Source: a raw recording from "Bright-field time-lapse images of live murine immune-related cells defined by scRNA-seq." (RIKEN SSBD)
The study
The depositors filmed single live mouse cells in bright field, then isolated each with an automated cell picker and profiled it by single-cell RNA sequencing, which gave its type. One set covers three cell lines (T cell, leukemia, hematopoietic progenitor); another covers primary CD4+ T, CD8+ T and B cells from blood.

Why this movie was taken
It is one recording of many in a collection pairing live-cell images with sequencing-defined types, and was not chosen for a particular event. This cell was typed as the leukemia line; the three lines were apparently imaged as a mixture (inferred from the file name). No treatment, stimulus or control is recorded; medium, temperature and substrate are unknown. Greyscale transmitted light, Nikon Ti2-E, 20x objective, one focal plane; there is no reporter, and brightness depends on optical contrast and focus. 30 frames, 1 min apart, 0 to 29 min. The field is 32 x 32 µm, enlarged 4x to 0.08 µm per pixel, with fixed contrast. The crop appears re-centred on the cell in each frame, so travel cannot be measured. Any other cell in view is of unknown type.

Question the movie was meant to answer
What do the outline, shape and internal bright-field texture of this cell look like over 29 minutes, and do they change?

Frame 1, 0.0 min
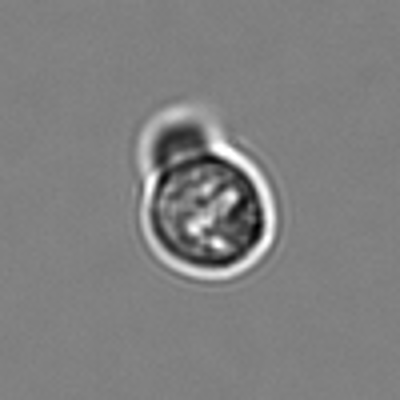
This is a single mouse leukemia cell, a blood-lineage cell that grows rounded and loosely attached. Its shape is normally set by a thin actomyosin cortex beneath the plasma membrane. Cortical tension and internal pressure keep such cells round, and a local weakening of the cortex or its membrane attachment, or local actin assembly, lets the surface bulge. Inside, a large nucleus usually fills much of the cell, with mitochondria, vesicles and granules packed into the remaining cytoplasm. With no label or stimulus, the recording tests how far this outline and texture change spontaneously over half an hour; contrast comes only from refraction and focus.

The cell now holds a compact, nearly round body about 9 µm across, with a sharp continuous edge that suggests an intact, tensed surface. Its interior is coarsely mottled, consistent with organelles and nuclear structure, though neither can be assigned separately. At one pole it carries a smooth, rounded lobe about 5 µm wide that lacks this texture. The lobe is probably a bleb or blunt pseudopod from which organelles are excluded, its softer edge suggesting that it lies at a different height. A small attached cell or fragment remains possible; retraction or reshaping of the lobe would favour a protrusion.

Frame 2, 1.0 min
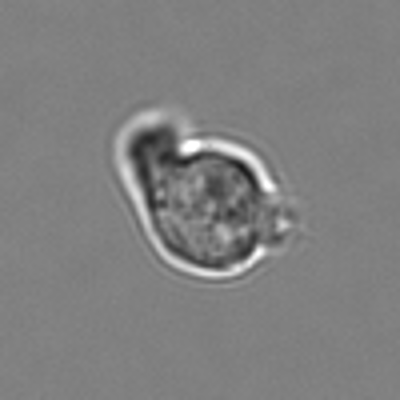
The leukemia cell is remodelling its surface at two sites within a minute, so the rounded shape is not a static resting state. The body's outline now runs straight into the smooth lobe along one flank, and the edge that separated them has gone. This favours a protrusion of this cell over an attached fragment, probably pushed out by cytoplasmic pressure, actin assembly or both, with most visible organelles still held back in the body.

Well around the cell from the lobe, a rough, granular projection about 3 µm long has appeared, with a faint thread at its tip. It could be a uropod-like rear with a retraction fibre, as in other crawling leukocytes, or a patch of membrane ruffles. The first would mean the cell is polarising, but direction of travel cannot be read here. The coarse bright patches inside have given way to finer mottling; organelle movement, cell rotation or a change in focal height could each explain that.

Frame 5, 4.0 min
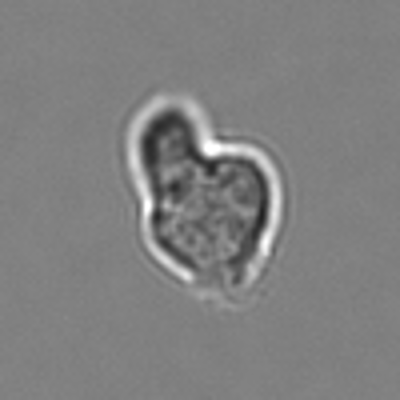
The leukemia cell rounds up and then stretches out again, now keeping two unlike ends. Midway, its body became nearly circular, the lobe shortened and the granular projection shrank to a thin spike. Within two minutes the lobe re-extended through a broad neck and the whole cell lengthened to about 17 µm. This retraction and regrowth, with mottled cytoplasm now continuing into the lobe's base, strongly supports a cell protrusion over an attached fragment.

The rough edge has reformed farther around the body, nearly opposite the lobe, as a thin, ragged, low-contrast sheet. Its rapid reshaping suggests actin-driven ruffles or a lamellipodium, so the earlier reading of this side as a possible uropod now looks less likely. In other crawling leukocytes a thick, necked lobe opposite a thin sheet is the uropod, shaped by myosin contraction; this lobe may be one, and the cell may be polarising. Without measurable travel, front and rear remain a guess.

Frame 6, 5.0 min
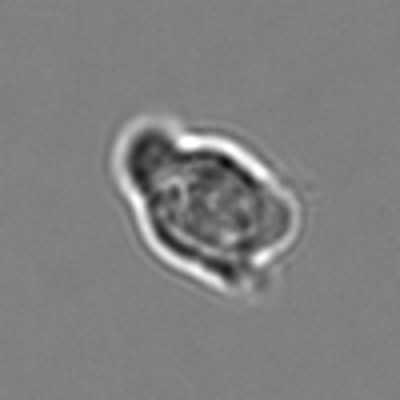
The leukemia cell withdraws its thick lobe while a new bulge swells at the other end, keeping the cell about 16 µm long. The lobe has shortened to a blunt knob, and the new bulge is smooth, about 5 µm wide and 2 to 3 µm deep, with almost none of the body's mottling. A clear, rounded protrusion that appears within a minute is probably a bleb: membrane pushed out by cytoplasmic pressure where the cortex is weak or detached, with organelles left behind. Actomyosin contraction in the lobe could supply that pressure, which would fit a uropod, but one interval cannot show the link, and a broad lamellipodium or a turn of the cell remains possible.

Beside the bulge, the ragged sheet has shrunk to a small tuft, so ruffling is giving way to smooth swelling at this end. A curved line now bounds part of the mottled interior; it may be the nuclear edge, or focus may have revealed it.

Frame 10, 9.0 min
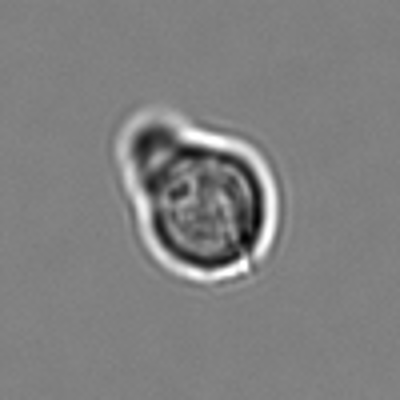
The leukemia cell takes back the smooth bulge and rounds up, while its thick lobe persists and swells again before shrinking. The bulge merged into the rounded body within a minute, leaving only a faint, thin sheet at that end. Such quick reversal fits a bleb, which in other cells is drawn back within 1 to 2 min as a new cortex forms beneath its membrane and contracts [PMC4632591], though a collapsing lamellipodium is also possible. Over the next two minutes the lobe broadened and filled with faint mottling. Cytoplasm was probably pushed from the contracting end toward the lobe, but no flow is visible. The lobe is now about 4 µm wide beside a 9 to 10 µm body, so its withdrawal at 5 min was one phase of a cycle.

The active opposite side is reduced to a small spike with a line running inward, perhaps a membrane fold or the remnant of the ruffling sheet. This spike stands some 50° around the margin from the blunt corner present a minute earlier, whereas the lobe has moved only about 10°. The lobe is therefore the stable pole, and activity wanders over the side facing it. The curved inner line suggested earlier as the nuclear edge follows the cell outline closely, so it may be only an optical edge fringe.

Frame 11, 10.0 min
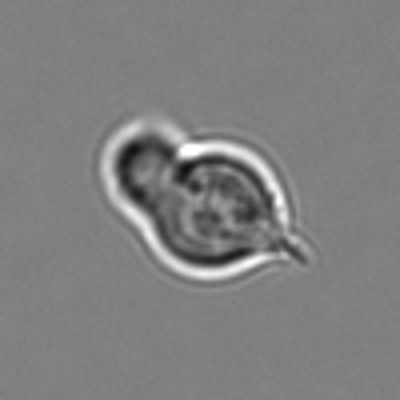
The leukemia cell lengthens again by extending at both ends, from about 13 to 17 µm including a spike, so the compact form it held from 7 to 9 min was reversible. The thick lobe swells from about 4 to 5 µm wide and its outline sharpens, while a broad neck keeps it continuous with the body. Cytoplasm pressed in by cortical contraction, new actin assembly or both could fill it; the deep notch on one side of the neck may mark local constriction, though no flow is visible.

On the opposite side, the spike is now about 3 µm long and nearly straight, and the body tapers into it, with faint lines converging on its base. This side is therefore active again, not just carrying the remnant suggested at 9 min. The spike may be bundled actin, a thin sheet seen edge-on, or a tether under tension. A tether would make this the rear and the swelling lobe the front, so the uropod reading of the lobe is weaker, but the axis itself persists.

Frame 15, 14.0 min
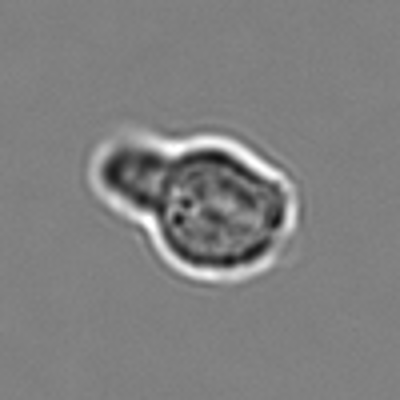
The leukemia cell goes through another round of contraction and stretching. The spike gave way within a minute to a faint, fan-like fringe, and by 12 min that end was smooth while the lobe had shortened to about 3 µm beside an oval body. The lobe then regrew into a finger about 5 µm long and 4 µm wide, as a ragged fold and then a small blunt bulge formed at the other end. Whole-cell actomyosin contraction followed by local relaxation or actin assembly could drive this.

The change from spike to fan favours an actin-rich sheet seen edge-on and weakens the tether reading at 10 min, although a released tether could also recoil. A thin, changeable sheet opposite a persistent necked lobe again suits a uropod, without proving which end leads.

Dark granules, probably vesicles or lipid droplets, change position faster than the lobe does. A pair lay about a quarter-turn around the body from the lobe at 11 min, whereas one dark body sat at the lobe's base at 13 min and two lie there now. The lobe turned by only a few degrees over these minutes, so organelle movement is likelier than whole-cell turning if these are the same granules; with one focal plane, they cannot be matched securely.

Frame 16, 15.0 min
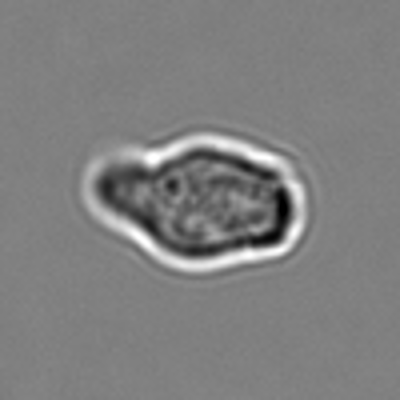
The leukemia cell stretches along its established axis, pushing out the end opposite the lobe while the body narrows. The small bulge there has broadened into a blunt, square-shouldered front about 5 to 6 µm wide, as the body thinned from about 9 to 8.5 µm and the cell gained about 1 µm in length. Contraction around the flanks could drive cytoplasm forward, with actin assembly flattening the end. Mottled cytoplasm now reaches close to this edge, unlike the clear bulge at 5 min, so the whole end is probably advancing rather than a bleb detaching from its cortex.

The lobe has shortened, and its neck has opened into a smooth taper on one flank, though a notch remains on the other. Its contents may be draining into the body, as in a contracting uropod, but no flow is visible. Only one dark granule is now clear at its base; the other has probably moved or left focus, and the finer texture may likewise reflect rearrangement or focus.

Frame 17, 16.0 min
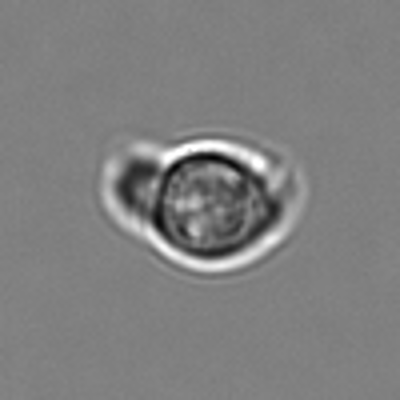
The leukemia cell contracts sharply, undoing the stretch of the previous minute. It shortens from about 15 to 13 µm and its body rounds up without widening from about 8.5 µm, so it has probably thickened in height, as whole-cell actomyosin contraction could cause. The square front has collapsed to a small point beside a faint, thin veil, so the advance suggested at 15 min was not sustained. The veil may be an actin-rich sheet left as the thicker cytoplasm withdrew.

The lobe persists as a knob about 3 µm long, but a dark body edge now crosses its base. A constricted neck could produce this, or the rounded body may overlap a lobe lying at another height; detachment is not shown.

Near the pointed end, a curved inner line stays circular while the outline tapers away. This weakens the edge-fringe explanation from 9 min and makes a nuclear boundary more plausible, though the rounded body lying over a thinner front could look similar. The coarser bright patches may reflect repacked organelles or focus.

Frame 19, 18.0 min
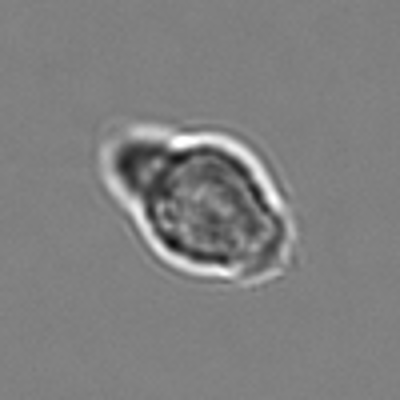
The leukemia cell lengthens again, rebuilding its active end and swinging its long axis around by roughly 20 to 30°. It grew from about 13 to 15 µm, first drawing that end into a hooked, dark-tipped taper with a notch on one flank. A minute later a broad, blunt, low-contrast end with a thin margin had replaced the point, offset toward the notched flank. Actin assembly probably shifted sideways there, as when other crawling leukocytes steer. The lobe also turned around the body, more gradually, so rotation of the whole cell may contribute.

The body also changed where it meets the lobe. At 17 min a bright body edge ran between the two, and the flank beside the lobe lost its dark rim, with mottled cytoplasm reaching a thin edge. By 18 min that flank is largely dark-rimmed again and the line across the lobe's base is broken beside a small bright patch. The body probably bulged briefly there and overlapped a lobe lying at another height, which argues against separation.

At 17 min the curved inner line again stayed round while the outline tapered, modestly supporting a nuclear boundary; it is now faint. The bright patches have given way to finer mottling, through organelle movement, rotation or focus.

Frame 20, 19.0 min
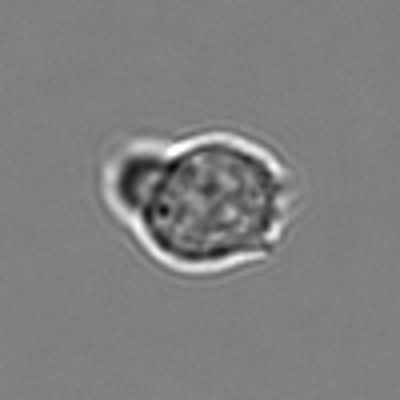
The leukemia cell contracts again, shortening from about 15 to 12.5 µm as its body rounds to about 9 by 10 µm. The blunt end built by 18 min has collapsed to a ragged edge with a small spike at one corner and a faint, fan-shaped veil beyond it. As at 16 min, the thicker cytoplasm has probably been pulled back by actomyosin, leaving a thin actin-rich sheet. This end has swung around the body by some 30°, while the lobe shifted only about 10° in the same rotational sense, so local reshaping of the margin probably adds to any whole-cell turning.

The lobe is now a rounder knob, and a dark edge again crosses its base. Its return with contraction fits a reversible narrowing or overlap by the rounded body.

Coarse bright patches also return, as at 16 min, suggesting that rounding repacks organelles or changes cell height and focus. A sharp dark granule lies near the lobe's base, probably a vesicle or lipid droplet moved or brought into focus.

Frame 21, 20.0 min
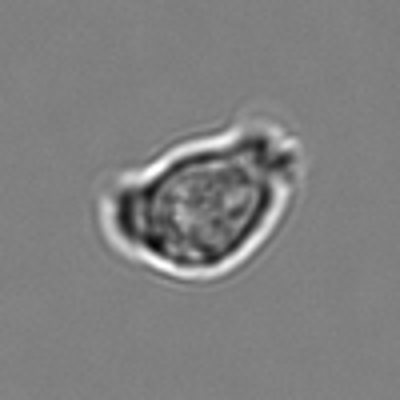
The leukemia cell lengthens again, from about 12.5 to 14.5 µm, by pushing out a small forked end from a new part of its margin. The ragged edge and spike of 19 min have smoothed into a taut flank, so protrusion has probably been switched off there while actin assembles next to it. The two dark prongs may be ruffles or folds of a thin sheet seen edge-on. The body narrows by only about 0.3 µm, so most of the added length lies in the protrusion, and flank contraction need not have driven it.

The lobe flattens into a broad cap about 2 µm deep, perhaps emptying into the body. It moves around the cell by roughly 20°, the active end by more, in the same sense. A dark patch at the lobe's base lies about where such a turn would carry the earlier granule, favouring some whole-cell rotation plus reshaping, although notch shading could mimic the granule.

The curved inner line rounds off short of the forked tip, again modestly supporting a large nucleus excluded from the protrusion.

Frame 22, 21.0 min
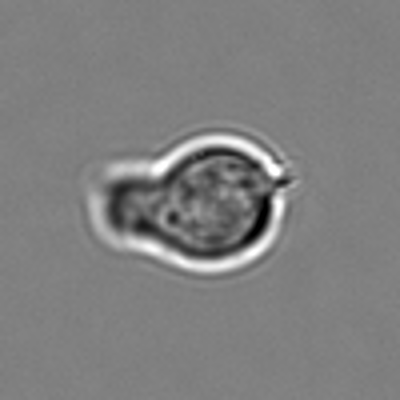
The leukemia cell shifts its extension from one end to the other: the forked protrusion collapses while the thick lobe refills. The lobe has grown from a cap about 2 µm deep to a blunt, faintly mottled finger nearly 5 µm long, and the body has rounded to about 8.5 µm. Overall length stays near 14.5 µm, so contraction of the body probably pushed cytoplasm into the lobe, although local actin assembly could also extend it and no flow is visible. The emptying suggested at 20 min was therefore temporary, another phase of the lobe's cycle.

At the opposite end only a short, dark spike remains, probably a folded remnant of the withdrawn sheet. This end has swung some 20° around the body while the lobe barely moved, favouring local reshaping over whole-cell rotation in this interval.

A sharp, round granule, probably a vesicle or lipid droplet, now lies inside the body near the lobe's base, separate from a dark patch along the neck. That patch may have been notch shading at 20 min, weakening its use as evidence for rotation.

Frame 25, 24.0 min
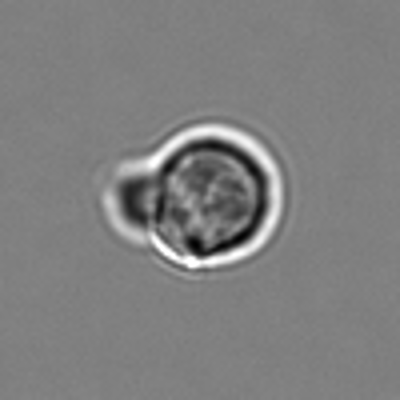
The leukemia cell goes through a faster contraction cycle, then alters its surface beside the lobe, away from its usual active end. By 22 min the spike was gone, the body was round and the lobe had shortened from nearly 5 to about 3 µm. At 23 min the end opposite the lobe spread into a broad, low-contrast edge with a faint veil, lengthening the cell from about 12 to 14 µm, but by 24 min it had rounded off smoothly. The lobe stayed short throughout, so this extension came mainly from reshaping of the body, probably by local actin assembly followed by actomyosin contraction.

The flank beside the lobe now loses its thick dark rim, as it did briefly on the same side of the lobe at 17 min, and mottled cytoplasm reaches a thin edge bounded by a dark wedge. A dark spot was already there at 23 min. This could be a shallow bulge or thinned margin beside a membrane fold, though tilt or focus could contribute. Its return suggests a spot next to the lobe where the cortex gives way repeatedly, so surface activity is not confined to the side facing the lobe.

The dark line across the lobe's base and the coarse patches again return with rounding.

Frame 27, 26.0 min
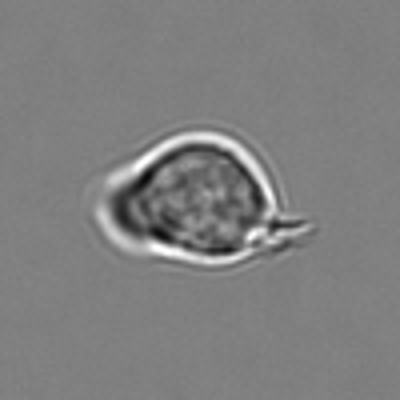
The leukemia cell moves its surface activity from the flank back to the end nearly opposite the lobe, then stretches into a teardrop. At 25 min the lobe shrank to a shallow cap as the flank bulged slightly, and the single dark wedge became a row of dark and bright spots lying farther from the lobe. By 26 min that flank is smooth and dark-rimmed again, and a forked projection about 4 µm long extends from the tapered end. The wedge was probably a fold or ruffle that shifted along the margin, with actin assembly driving the new fork, though whole-cell turning or separate protrusions could look the same at one-minute sampling.

The flank activity at 24 min was therefore brief, so the lobe-to-active-end axis is flexible rather than lost. The fork resembles that of 20 min, suggesting a recurring folded sheet.

The lobe refills into a broad cone joined smoothly to the body, and the dark line across its base opens as the coarse patches give way to finer mottling, again consistent with reversible narrowing or overlap during rounding.

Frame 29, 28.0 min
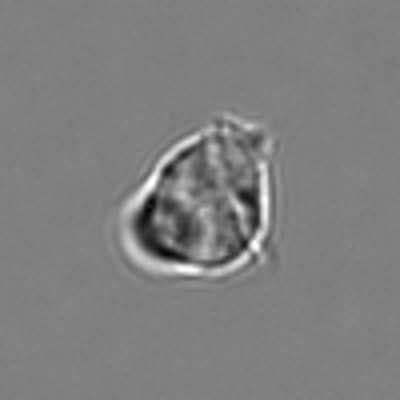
The leukemia cell abandons its forked protrusion and builds a new ragged edge about 70° around its margin. By 27 min the fork had collapsed to a small hook, while the whole end spread into a broad, flattened face with a thin, low-contrast edge on one side. A minute later the ruffled edge stood at the opposite corner, leaving only a bright nub near the old site and a line running inward, probably a membrane fold. The nub, if it is the fork's remnant, did not follow the new edge around the cell, so actin assembly probably switched sites, with whole-cell rotation contributing less.

The lobe first became more clearly necked, then broadened into the body as a blunt, dark-rimmed end about 20° around in the same sense. Its contents may have drained into the body as the neck opened, though no flow is visible. The bright streaks now running from the new edge into the body could be surface wrinkles or realigned organelles; focus may also contribute.

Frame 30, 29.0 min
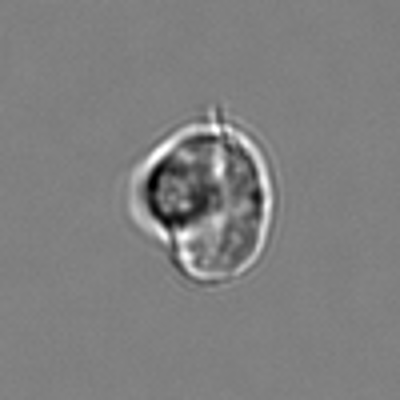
The leukemia cell ends the recording in another contraction, its body shortening from about 13.5 to 11 µm as its ragged edge collapses to a thin spike about 2 µm long. The spike stands at one corner of the old edge, with a bright line running inward, probably a folded remnant of the actin-rich sheet. The nub is gone and that flank is smooth, as expected if the cortex has tightened there.

Beside the lobe, a mottled bulge about 6 µm wide has rounded out without a dark rim, on the side where the flank thinned at 17 and 24 min. Cytoplasm displaced by contraction may be filling it. The lobe's dark rim now curves inward around a compact, granular region, perhaps thicker cytoplasm overlapping a thinner margin; focus could contribute. The lobe, now a shallow cap, has shifted about 30° toward the spike while the spike stayed put, favouring reshaping over whole-cell rotation.

Over 29 minutes, then, outline and texture change continually. Most single changes reverse, but the cell ends in a form it had not taken before. No division occurs, and travel cannot be judged.

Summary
This leukemia cell behaved as a small, polarised contractile system. Its surface probably reflects a balance between actomyosin tension, internal pressure and local actin assembly, although none of these was labelled. It began as a round body about 9 µm across with a smooth, organelle-poor lobe (0 min). By 4 min it had lengthened to about 17 µm, with a ragged, thin sheet nearly opposite the lobe. A smooth, bleb-like bulge appeared at 5 min and was gone by 6 min, and the cell stayed compact from 7 to 9 min. It then repeatedly stretched and rounded, contracting notably at 16, 19, 22 and 24 min, while the lobe emptied, narrowed and refilled (a knob at 16 min, a finger nearly 5 µm long at 21 min). The lobe moved gradually, by about 70° in all, whereas activity on the other side jumped between sites (about 75° from 18 to 20 min) and alternated between spikes, forks, veils and blunt fronts. A flank beside the lobe thinned at 17 and 24 min and bulged at 29 min. The cell finished about 11 µm long, plus a thin spike, with a shallow lobe (29 min).

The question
Yes: outline, shape and visible texture all change, mostly within one-minute intervals. The outline alternates between rounded with a lobe (0, 7 to 9, 24 min) and elongated (4, 15, 26 min), and ends as a broad, asymmetric body with a spike (29 min). Many changes reverse, but the final form does not match the first. Texture is coarsest at 0 and 28 to 29 min and finest when the cell is long (4, 26 to 27 min). The movie answers clearly for outline and shape, but only partly for texture, because rotation, height and focus could alter it without organelle movement. It cannot show travel or the cause of the changes. Three other recordings of this line show comparable lobes, thin sheets and continual reshaping, while one T-cell-line recording stays nearly round, so this behaviour is not unique to this cell; so few cells cannot define the line.

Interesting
1. The lobe persists through repeated shortening and refilling (0, 9, 16, 21 min), shrinking to a cap by 29 min. Ordinary blebs expand in 10 to 30 s and retract in 1 to 2 min [PMC4632591], so a lobe lasting 29 min is more likely a uropod or another stable, pressure-filled extension. I am confident it belongs to the cell, but unsure of its identity. Uncropped tracking with myosin and ezrin/CD44 markers would test this; mild myosin inhibition should alter its cycling.

2. Spikes and forks recur at the active end, often with a line running inward (9, 21, 29 min). They may be folded actin sheets seen edge-on. Confidence is moderate; filopodia or tethers remain possible. Faster three-dimensional imaging with LifeAct and a membrane dye, plus Arp2/3 inhibition, would separate these.

3. Coarse texture accompanies rounding: its contrast falls as the cell lengthens (rank correlation about -0.55 over 1 to 27 min). A curved inner line sometimes stays round as the outline tapers (16, 17 min). Contraction may repack organelles around a stiff nucleus. The association is fairly secure, but confidence in this cause is low, because changes in cell height and focus could produce both. Nuclear and mitochondrial dyes with focal stacks would test it.

